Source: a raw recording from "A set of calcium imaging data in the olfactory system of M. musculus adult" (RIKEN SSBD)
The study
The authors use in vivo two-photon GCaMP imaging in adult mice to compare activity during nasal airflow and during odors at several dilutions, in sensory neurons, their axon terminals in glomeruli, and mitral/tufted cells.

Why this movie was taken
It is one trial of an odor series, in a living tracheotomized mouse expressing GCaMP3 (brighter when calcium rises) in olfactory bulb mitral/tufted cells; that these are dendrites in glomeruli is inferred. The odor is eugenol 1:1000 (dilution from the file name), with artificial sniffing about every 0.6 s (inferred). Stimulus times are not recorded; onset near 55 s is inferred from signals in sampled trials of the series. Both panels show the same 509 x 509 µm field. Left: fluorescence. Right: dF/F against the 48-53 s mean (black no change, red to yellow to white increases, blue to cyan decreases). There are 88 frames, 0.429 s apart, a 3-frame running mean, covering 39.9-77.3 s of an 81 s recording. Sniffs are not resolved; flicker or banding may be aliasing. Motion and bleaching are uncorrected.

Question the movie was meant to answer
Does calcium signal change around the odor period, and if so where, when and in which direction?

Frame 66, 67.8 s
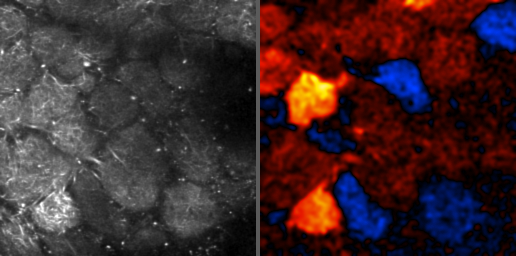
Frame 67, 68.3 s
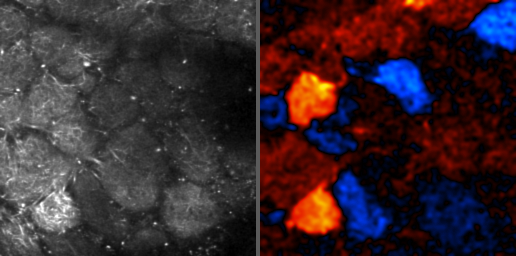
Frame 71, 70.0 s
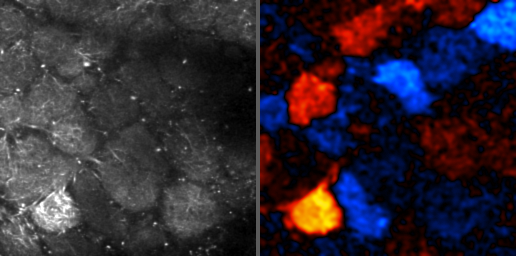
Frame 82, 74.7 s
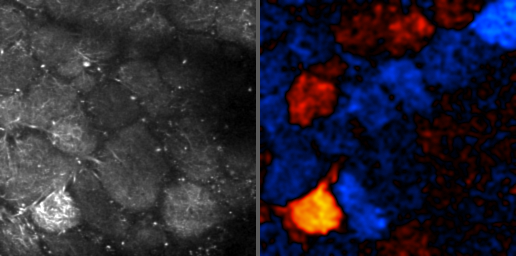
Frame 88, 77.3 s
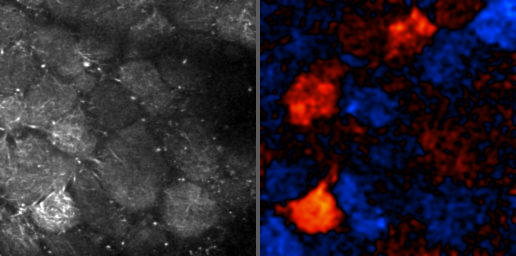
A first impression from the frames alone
Much post-odor suppression adjoins the glomeruli that stay active. Seen: after the shutdown the elongated glomerulus is low directly beside the still-active densely branched one, and low patches lie around the still-active broad one. In the notes, the densely branched glomerulus goes from about 70% to 40% above reference between 70.0 and 77.3 s while the elongated one recovers from nearly 20% to about 10% low. Inference: the surviving glomeruli may actively inhibit their neighbours through short-axon and periglomerular cells. That could explain the elongated glomerulus, which had little sniff rhythm and so did not fit lost airflow drive. The corner glomerulus is far from any active glomerulus in view, so two mechanisms may be needed.

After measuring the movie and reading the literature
Post-odor dips: no clear link to active neighbours
After the smell ends, 6 of 25 measured regions dip below their starting brightness, in the same places in two trials, but only 3 of those 6 touch the two glomeruli that stay strongly active, about what chance would give, and the cause was not tested.

The decisive tests could not be run: no other odor, no trial with the dense glomerulus silent, no manipulation. What follows is one field, one odor, two trials, and it shows no cause.

When eugenol ends, 6 of 25 measured regions of mitral/tufted dendrites fall more than 8% below their pre-odor level, while a densely branched and a broad glomerulus stay bright. The first reader saw an elongated glomerulus sink beside the dense one and proposed that survivors inhibit their neighbours. The pair is real: +64% against -25% at 68-71 s. The pattern repeats in the one other trial, and drift and saturation are negligible.

As a spatial rule it does not hold for the two glomeruli the reader named. Only 3 of the 6 dipping regions touch them, and the two deepest do not. Three of 9 touching regions dip, against 3 of 14 others; distance and depth are unrelated (rho 0.03), in both trials and with the bright borders removed. Random pairs do as well in 21% of draws. A planted 15-20% effect would usually have been seen, a 5-10% effect not. One result points the other way: counting mildly elevated regions (above +8%) as active, 6 of 6 dipping regions touch one, against 6 of 13 others (p 0.034), but not at stricter cut-offs, without correction and with no relation to depth.

Time courses do not single out the neighbour. Elongated varies inversely with dense afterwards, but the remote corner does so equally and shares its recovery curve (r 0.97, 0.94). During the odor the pair rose together, although shared drive could hide inhibition. In trial 2 the broad glomerulus stayed more active, yet three low patches beside it deepened by at most 1%.

I could not replace the idea with a demonstrated one. All six dipping regions had been excited, but response size and decline do not predict depth once all regions, or only responsive ones, are counted. Sniff rhythm weakens in corner and compact and elongated goes flat, yet elongated had little rhythm to lose, as the reader noted. Adaptation, reduced input or distance-independent inhibition remain inferences.

Post-odor suppression of excited glomeruli is already reported in mouse, with eugenol among the odors (PMC13066794). Mapping found strong lateral inhibition scarce and unorganized (PMC6367436), while PMC4801895 reports brief distance-dependent effects. The source paper was not found. A selective link within the one pair stays possible, at about 15%.

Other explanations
1. Inhibition of neighbours by the strongly active pair. About 15% as a contributor to the elongated dip, about 5% as a general rule.
For: contact; elongated was weakly rhythmic; post-odor dense against elongated r -0.81 and -0.49; elongated and dense scale together between trials (0.82 and 0.87); the looser +8% cut-off gives 6 of 6 contacts, p 0.034.
Against: remote corner gives r -0.90 and -0.45 and scales 0.79. During the odor, dense was brighter still while elongated was up about 60% and moved with it, r 0.88 and 0.92; common odor drive could mask inhibition then. Detrended post r is +0.41 and -0.24. Broad was stronger in trial 2 (+53 against +39%) but g37, g5 and g12 deepened by no more than 1%. g24top, the mild neighbour of compact, was +4% in trial 1 and +19% in trial 2, yet compact was deeper in trial 1 (-34 against -30%).

2. Lateral inhibition that is not distance-dependent, about 20%. Fits the literature; untested here.

3. Lost airflow drive alone, about 15%. For: corner and compact lose rhythm. Against: rhythm persists in dense, broad and g29; elongated had little.

4. Artefact, about 3%. Against: drift at most 0.3 px, 0.1% saturation, replicate trial.

These overlap and do not sum to one.

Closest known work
PMC13066794, nearest (passages opened): two-photon imaging of mouse mitral/tufted dendrites in glomeruli, eugenol among the odors; ON-responding glomeruli are suppressed after the odor for seconds. Same: post-odor suppression of excited glomeruli. Differs: GCaMP6f, 5 s odor; no nearness test in the passages read. Left as new here: only a nearness test in one field, which found no dependable link.

PMC6367436 (passages opened): strong lateral inhibition is scarce, from about 5% of unorganized glomeruli, at a rate roughly constant to 1 mm. Differs: light-driven, spikes.

PMC4801895 (passages opened): distance-dependent but asymmetric lateral inhibition, under 50 ms; this counts against a purely distance-free view. Differs: far briefer than a dip of about 10 s.

PMC4219419 (passages opened): discusses interglomerular inhibition and slow mitral modulation; no post-odor nearness test in passages read.

PMC4585128 (not opened, abstract): habituation after a 30 s odor attributed to reduced peripheral input.

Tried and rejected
- Odor history as predictor of dip depth: I held this until a check. It depended on leaving out the active pair and including non-responsive regions; withdrawn.
- Post-odor anticorrelation of dense with elongated as evidence for inhibition: remote corner shows the same.
- High-pass correlations and pre-odor SDs in a check leaked the odor steps; redone after slicing.
- Antiphase of dense with corner, compact and g37 (r -0.49 to -0.77): aliased sniff rhythm at 0.28 cycles per frame, as predicted for 0.6 s, with different phases.
- Earlier drop of elongated: fits raster row timing (scan direction assumed).
- Bleed from bright neighbours hiding dips: dropping a 20 um ring changes nothing.
- Contact with any region above +8%: positive at that cut-off only, so kept as a weak lead, not a finding.
- Could the processing produce it? The 3-frame mean blurs timing by about 1 s and the scan aliases sniffs, so fast ordering is unsafe. The 4 um blur affects borders only. The 48-53 s reference sets the size of each percentage, and the unsubtracted offset distorts dim tissue (g8). None would create a repeatable region-shaped dip.

